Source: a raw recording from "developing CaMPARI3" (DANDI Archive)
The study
CaMPARI is a fluorescent calcium sensor that violet light converts permanently from green to red while calcium is high. It also dims reversibly on binding calcium, opposite in sign to GCaMP. Candidate variants and CaMPARI1 were expressed in mice with viral vectors and compared by two-photon imaging of living visual cortex.

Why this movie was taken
One of many recordings made to compare variants. It shows CaMPARI1 variant 15, delivered by retro-orbital PHP.N-capsid virus, in living mouse phpV15-2 (P60), visual cortex, 80 µm deep by the recording's name, 950 nm excitation, during visual stimulation (type and timing not stored). Left: fluorescence; a calcium rise darkens it. Right: same area, fall below each pixel's 85th percentile in noise units (1 black, 10 white); a calcium rise brightens it. 150 frames, 0–59.6 s, 0.4 s apart, each averaging 12 raw frames, smoothed in time and space. Crop of 172x172 from 512x512 px, enlarged 2-fold; no scale. Place and time were chosen using the authors' traces, so not a random sample. Motion and bleaching are uncorrected; flickering mottle is noise, and movement, bleaching, stray light or vessel shadows can also show.

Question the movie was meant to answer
Does this variant's fluorescence change locally during the recording, and if so where, when and for how long?

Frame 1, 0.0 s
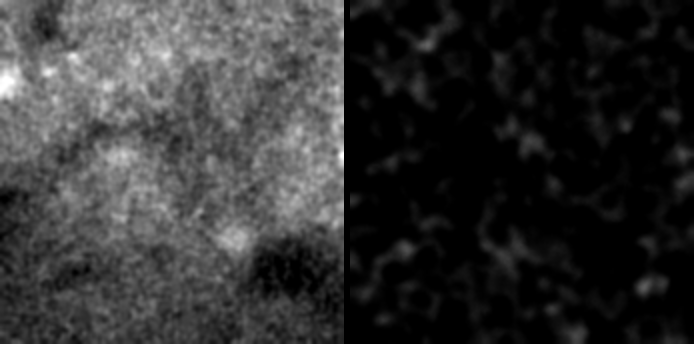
The tissue is superficial visual cortex of a living mouse, about 80 µm down and so probably layer 1, where pyramidal apical tufts, incoming axons and astrocyte processes are interwoven among few cell bodies. The virus reached the brain through the blood, and transduced cells, presumably mostly neurons, now make CaMPARI1 variant 15. When a neuron fires or receives strong input, calcium enters through voltage-gated channels and synaptic receptors, binds the sensor and dims it; pumps and exchangers then clear the calcium and fluorescence returns. The recording probes this reversible dimming during visual stimulation, rather than the permanent violet-driven conversion.

No local calcium rise stands out yet, though one frame cannot show whether the tissue is at its low-calcium level. Sensor fluorescence is spread through a grainy neuropil with no clearly outlined somata. The few compact bright spots could be processes or autofluorescent material, and the larger rounded one touching the dark area could also be a small cell body. That large dark area and the curved dark band are probably vessels or their shadows, since sensor is absent from blood; they do not stand out in the fall map, so they are not fresh calcium responses. The map holds only faint scattered patches, including inside the close-up, consistent with noise.

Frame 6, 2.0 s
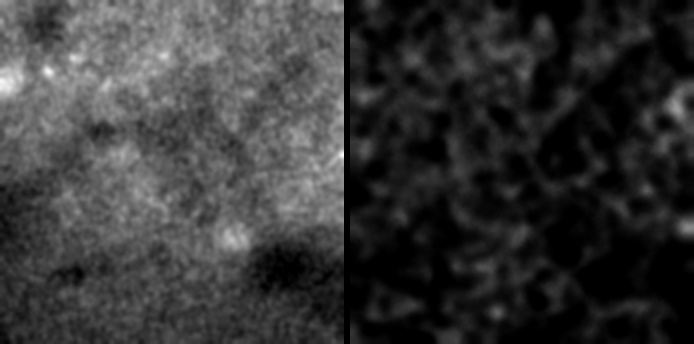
Sensor fluorescence begins to sag weakly across much of the neuropil, without any single cell or process standing out. From about 1.2 s the fall map fills in, and by 2.0 s a low, patchy network covers the upper and left tissue, with somewhat stronger spots near the right edge. The large vessel-like dark area stays silent, as expected where there is little sensor to dim.

A shared calcium rise in many axons and dendrites too fine to resolve could do this, since neuropil often follows the summed activity of local and incoming fibres. The evidence is not yet strong. Over the same interval the dark band's edge tightens into a compact spot and a fine process appears near the right edge, hinting that the brain shifted slightly in depth. Early bleaching would also lower fluorescence broadly. A calcium response should recover as calcium is cleared; bleaching should not.

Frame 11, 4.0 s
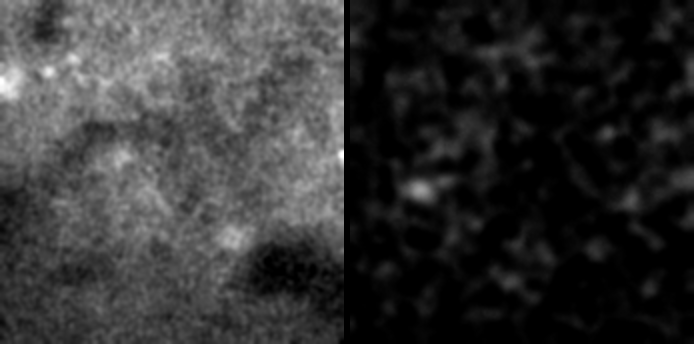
The broad dimming of the neuropil bottoms out and largely recovers while one small site becomes the strongest candidate for a local calcium rise. Fluorescence across the field is lowest at 2.4 s, about 2% below its starting level, and is most of the way back by 4.0 s. In the neuropil left of centre, a diffuse fall appears at 2.4 s, strengthens by 2.8 s, then contracts to a compact spot that is deepest at 3.6–4.0 s, when its surroundings have quietened. Calcium could have risen across a small group of processes and then cleared from most of them, staying high in one dendritic segment, bouton cluster or astrocyte process. No cell outline identifies the source.

The wider recovery makes bleaching a poor explanation for the earlier sag. It does not prove neural activity, because tissue in focus also changes: the compact dark spot spreads back into a curved band, a second dark spot lower left fades, and a fine oblique process sharpens near the centre. A small brain shift in depth may have contributed, although sideways displacement is negligible. The focal site could also be displaced structure, so its return to baseline will matter.

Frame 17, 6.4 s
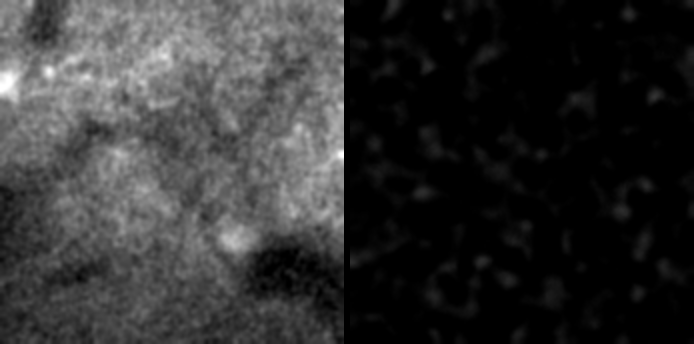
The focal site begins to recover more slowly than the neuropil around it, as expected if calcium lingers in one small compartment before it is cleared and the sensor releases it. Its fall stays strong to about 4.8 s and weakens from 5.2 s. By 6.4 s the fall map shows little there, but that display suppresses small falls: the site's own fluorescence has regained only a little over a third of what it lost. The surrounding neuropil, by contrast, is already at or above its starting level. The site stays in place while fading, which favours a transient in one small compartment over steady bleaching. The gradual decay probably combines pumps and exchangers removing calcium, slow unbinding from the sensor and the temporal smoothing.

A reversible focus shift remains possible. A dark streak in the lower left sharpens again, and the bright patch beside the large vessel-like area strengthens as the focal fall weakens. A second, weaker fall at 5.2–5.6 s sits where a bright punctum among the upper-left spots vanishes; local calcium or the punctum leaving focus could explain it.

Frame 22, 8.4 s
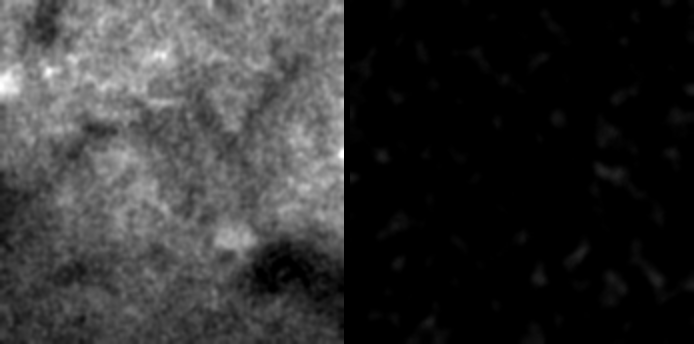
The focal site completes most of its recovery while the neuropil settles at a bright level, and no new local calcium rise appears. The site's fluorescence, still well below its start at 6.4 s, climbs steadily and is close to its starting level by 8.4 s. Its transient therefore lasted about 4–4.5 s at half depth but took roughly 7 s from first sag to near-complete recovery. That slow tail fits gradual calcium clearance and slow release from the sensor, though tissue drifting back into place could look similar. The fall map is nearly empty across the left and centre by 8.4 s, leaving only weak, shifting patches toward the right and below. Fluorescence across the field is now slightly above where it began, which argues against appreciable bleaching so far.

What else changes looks structural. A dark V-shaped band sharpens right of centre from about 7.6 s while the lower-left dark streak blurs, with no matching strong fall in the map. The V is probably a branching capillary or its shadow coming into focus as the brain drifts slightly in depth. Such drift continues without a focal signal here, so it need not produce one, though it could still have contributed earlier.

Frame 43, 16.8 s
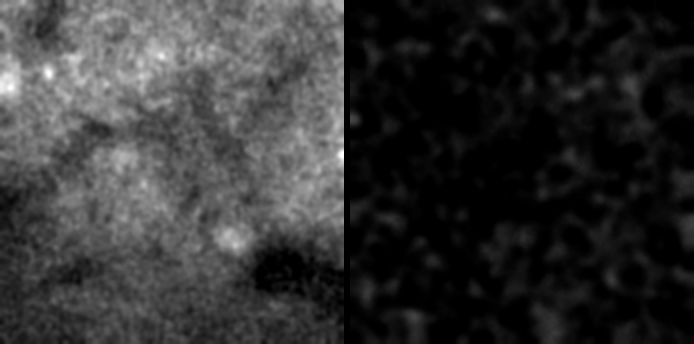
The neuropil dims again across the field and recovers, much as it did at the start. Fluorescence drops quickly after 8.8 s, is lowest at 10.0–10.4 s, about 4% down, and is half recovered by 11.2 s. A weaker dimness lingers to about 13 s before the fall map almost vanishes at 15.2 s and begins to return by 16.8 s. This low point comes 8 s after the first one at 2.4 s, and recovery again rules out bleaching as the main cause. A shared calcium rise in many fine axons and dendrites could do this if a stimulus repeats, as could a blood-volume rise that absorbs light.

The capillary-like V seems at first to offer a clue: its upper arm is clear when the map is quiet (8.4, 14.0 and 15.2 s) and blurs near 10 s. The link does not hold more widely, because the arm was also fairly clear during the first dimming at 2.0 s and remains so at 16.8 s as dimming returns. Slow shifts in depth therefore do not readily explain the broad dimming. The earlier focal site dips more weakly here and stays low until about 12 s, slightly outlasting its surroundings. Nothing as strong as its first transient recurs.

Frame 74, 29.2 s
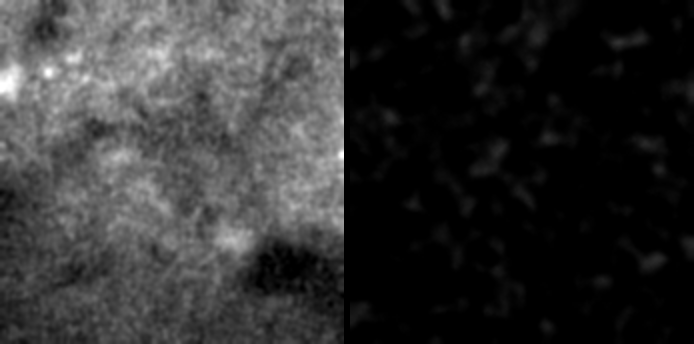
The neuropil dims and recovers twice, keeping the spacing of the earlier falls. Fluorescence is lowest at 18.4 s, about 5% below the preceding peak, recovers slowly through 21.6 s, stays high to about 25 s, then falls to a second low at 26.4 s and is back by 29.2 s. Four low points have now come 8 s apart. Such regularity suggests a repeating drive, such as a visual stimulus producing summed activity in unresolved axons and dendrites or an evoked blood-volume change; stimulus times are missing, so neither can be assigned. Fluorescence still returns to its upper level almost halfway through the recording, so bleaching remains small.

At the first of these low points, two small patches fall well beyond the general dimming. One is a short arc between the centre and the bright body beside the vessel-like area, and the other lies below the earlier focal site. Each stays in place for only about a second, so they could be brief local calcium rises or noise and small displacements riding on the broad fall. The earlier focal site dips only modestly.

The V, the curved band and the lower-left streak sharpen and blur without following the dimming. Focus therefore continues to shift, but not in a way that explains these swings.

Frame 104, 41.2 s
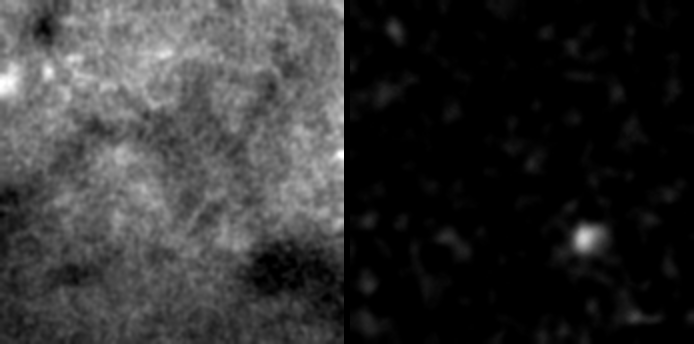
A compact, sensor-rich structure beside the large vessel-like area dims abruptly, making it the strongest local candidate for a calcium rise so far. It is bright and silent in the fall map at 40.0 s, begins to fall at 40.4 s, and by 41.2 s has nearly faded into its surroundings while the rest of the map is quiet. Calcium entry into a process or a small cell body could do this within about a second; no outline identifies the cell.

Tissue movement is a serious alternative. Fine processes sharpen near the centre as an upper-left punctum weakens, so the plane may have shifted, and the fall begins at the structure's edge nearest the vessel before spreading across it. Against simple loss of focus, a faint trace of the structure stays in its original place, and earlier sharpening and blurring of nearby processes did not remove it.

Before this, the neuropil dims broadly from 32.4 s, is lowest at 34.0–34.4 s, about 6% down, then recovers fully by 39.2 s, again 8 s after the previous low point. The focal site left of centre, seen early in the recording, falls again at 34.8–35.2 s. It becomes almost as dark as in its first event, well beyond its surroundings, but is strongest for only about a second and weak by 36.8 s. A second event at nearly the same place supports a local responsive compartment, although one near-repeat is not proof.

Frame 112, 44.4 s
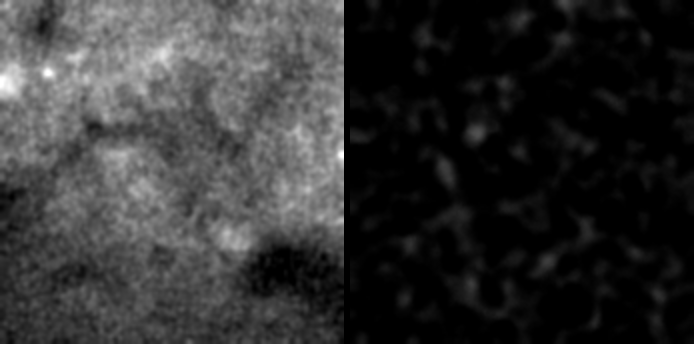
The sensor-rich structure beside the large vessel-like area recovers gradually, as it would if calcium were cleared from it over a few seconds. It is darkest at 41.2–41.6 s, still clearly below its surroundings' share of the dimming at 42.4 s, and has regained little more than half of its lost fluorescence by 44.4 s, although the fall map there already looks nearly empty. The structure brightens where it faded, without moving appreciably, which suits a change within it. A fine oblique process near the centre sharpens until about 43.6 s and then fades while an upper-left punctum sharpens, so the focal plane is unsteady and an in-and-out shift cannot be excluded.

The neuropil meanwhile dims broadly, with its low point at 42.4 s, on the same 8 s spacing, and largely recovers by 44.4 s. The structure had begun to fall 1–2 s before this, so its event is not simply part of the broad one. Two weak falls linger left of centre; the upper one lies along the curved dark band, which becomes more distinct, so vessel displacement could explain it as well as calcium. The broad dimming could be summed neuropil activity or a blood-volume change, but not bleaching.

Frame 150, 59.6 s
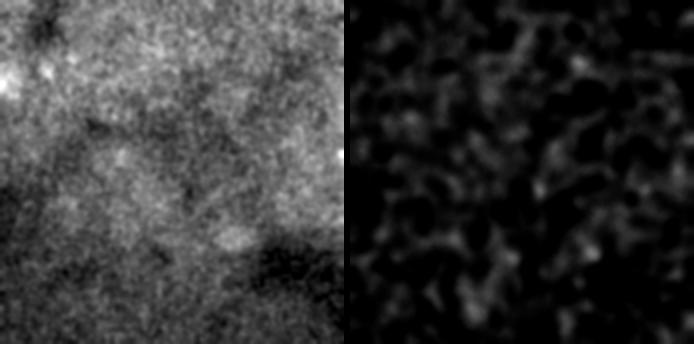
The neuropil goes through two more broad dimmings and is recovering again as the recording ends. Fluorescence peaks at 47.6 s, reaches the deepest low of the recording at 50.4 s, about 6% down, returns by 54.8 s, and falls to a last low at 58.4 s before starting back up by 59.6 s. These lows keep the 8 s spacing. A faint rounded patch left of centre lasts from 52.4 to 53.2 s but fades with its surroundings. The early focal site dims in both lows, only moderately more than its neighbours. Late recovery still excludes bleaching as the main cause.

The sensor-rich structure beside the large vessel-like area first regains nearly all its fluorescence by 47 s, so its recovery took about 6 s in all. It then takes part in both dimmings, falling clearly at 49.6–51.2 s to about two-thirds of its earlier depth, and remains somewhat dimmer afterwards. Its fall near 41 s still differs, because it began before the broad dimming and left the rest of the map quiet. At 59.6 s the fine oblique process near the centre is visible while the structure stays fairly bright, so the two do not always trade places; this modestly weakens the focus-shift explanation without proving calcium.

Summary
Calcium enters active neurons and glia, binds CaMPARI1 variant 15 and reversibly dims it; pumps and exchangers then restore fluorescence. The unresolved neuropil dimmed by about 2–6% and recovered eight times, without cumulative bleaching. Its low points, at 2.4, 10.4, 18.4, 26.4, 34.4, 42.4, 50.4 and 58.4 s, are 8 s apart throughout.

Two compact sites stood out. One, left of centre, darkened from about 1.6 s, was lowest at 3.6–4.0 s and was close to its start by 8.4 s; it fell again, almost as far but more briefly, at 34.8–35.2 s. The other, a sensor-rich structure beside the large vessel-like area, dimmed from 40.4 s, was lowest at 41.2–41.6 s, had regained little more than half by 44.4 s and nearly all by 47 s. It also took a clear part in the broad fall near 50 s. Sideways movement was far below the size of either site. Fine processes and the capillary-like V came and went, so focus was unstable, but their sharpness did not follow the 8 s dimming.

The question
Partly answered. Fluorescence does change locally and reversibly. The left-of-centre site is dimmed for about 4 s at half depth (clear at 4.0 s), with a shorter near-repeat at 34.8 s. The structure beside the vessel-like area is dimmed for about 3.5 s at half depth (clear at 41.2 s, where its bright patch is almost lost). Two other small patches fell for about a second at 18.4 s. The neuropil as a whole dims every 8 s; 15.2 and 31.6 s show quiet states.

The movie does not establish that calcium caused these changes. Neither site has a cell outline, the structure's strong isolated fall happened once, and focus moved. The left site is the better candidate for a repeated local response; the structure gives the largest single fall. Stimulus times are missing, so no change can be assigned to a particular stimulus.

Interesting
1. The 8 s dimming is probably locked to the visual stimulus. A published mouse visual-cortex protocol used 4 s of blank screen and 4 s of drifting grating, 40 trials in 320 s (PMC4846379), and this recording's full length is about 321 s. A deeper recording from the same mouse and one from another mouse show the same period at nearly the same delay within each 8 s cycle; three other recordings show it weakly or not at all. The dimming grows with tissue brightness and is slight in the dark vessel-like area, which argues against added screen light. Shared neuropil calcium is plausible, since neuropil responds reliably to gratings (PMC5519560). Blood-volume change is a serious rival: gratings also lower the two-photon signal of calcium-insensitive GFP in mouse visual cortex (PMC12119086). The rhythm is secure, its link to the stimulus likely, its cause open. Test by changing the stimulus period, blanking the screen and imaging a calcium-insensitive protein alongside vessel diameter.

2. The structure beside the vessel-like area might be a small cell body, a dendrite or a perivascular astrocyte process with its own calcium rise. It faded in place 1–2 s before the broad dimming while the rest of the field stayed quiet. But the fall began at its vessel-facing edge and shifted across it at 40.4–41.6 s and again near 50 s, which suits movement or vessel widening. Confidence in calcium is low to moderate. Test with a second-colour structural label, cell-specific expression and rapid z-stacks.

3. The left-of-centre site dimmed with the first and fifth broad falls more than with the others. If eight directions were shown in order, four trials apart would be opposite directions of one orientation, as expected of an orientation-tuned dendrite or bouton cluster. This is a guess from two events. Test with known stimulus order, many repeats, motion correction and sparse labelling.

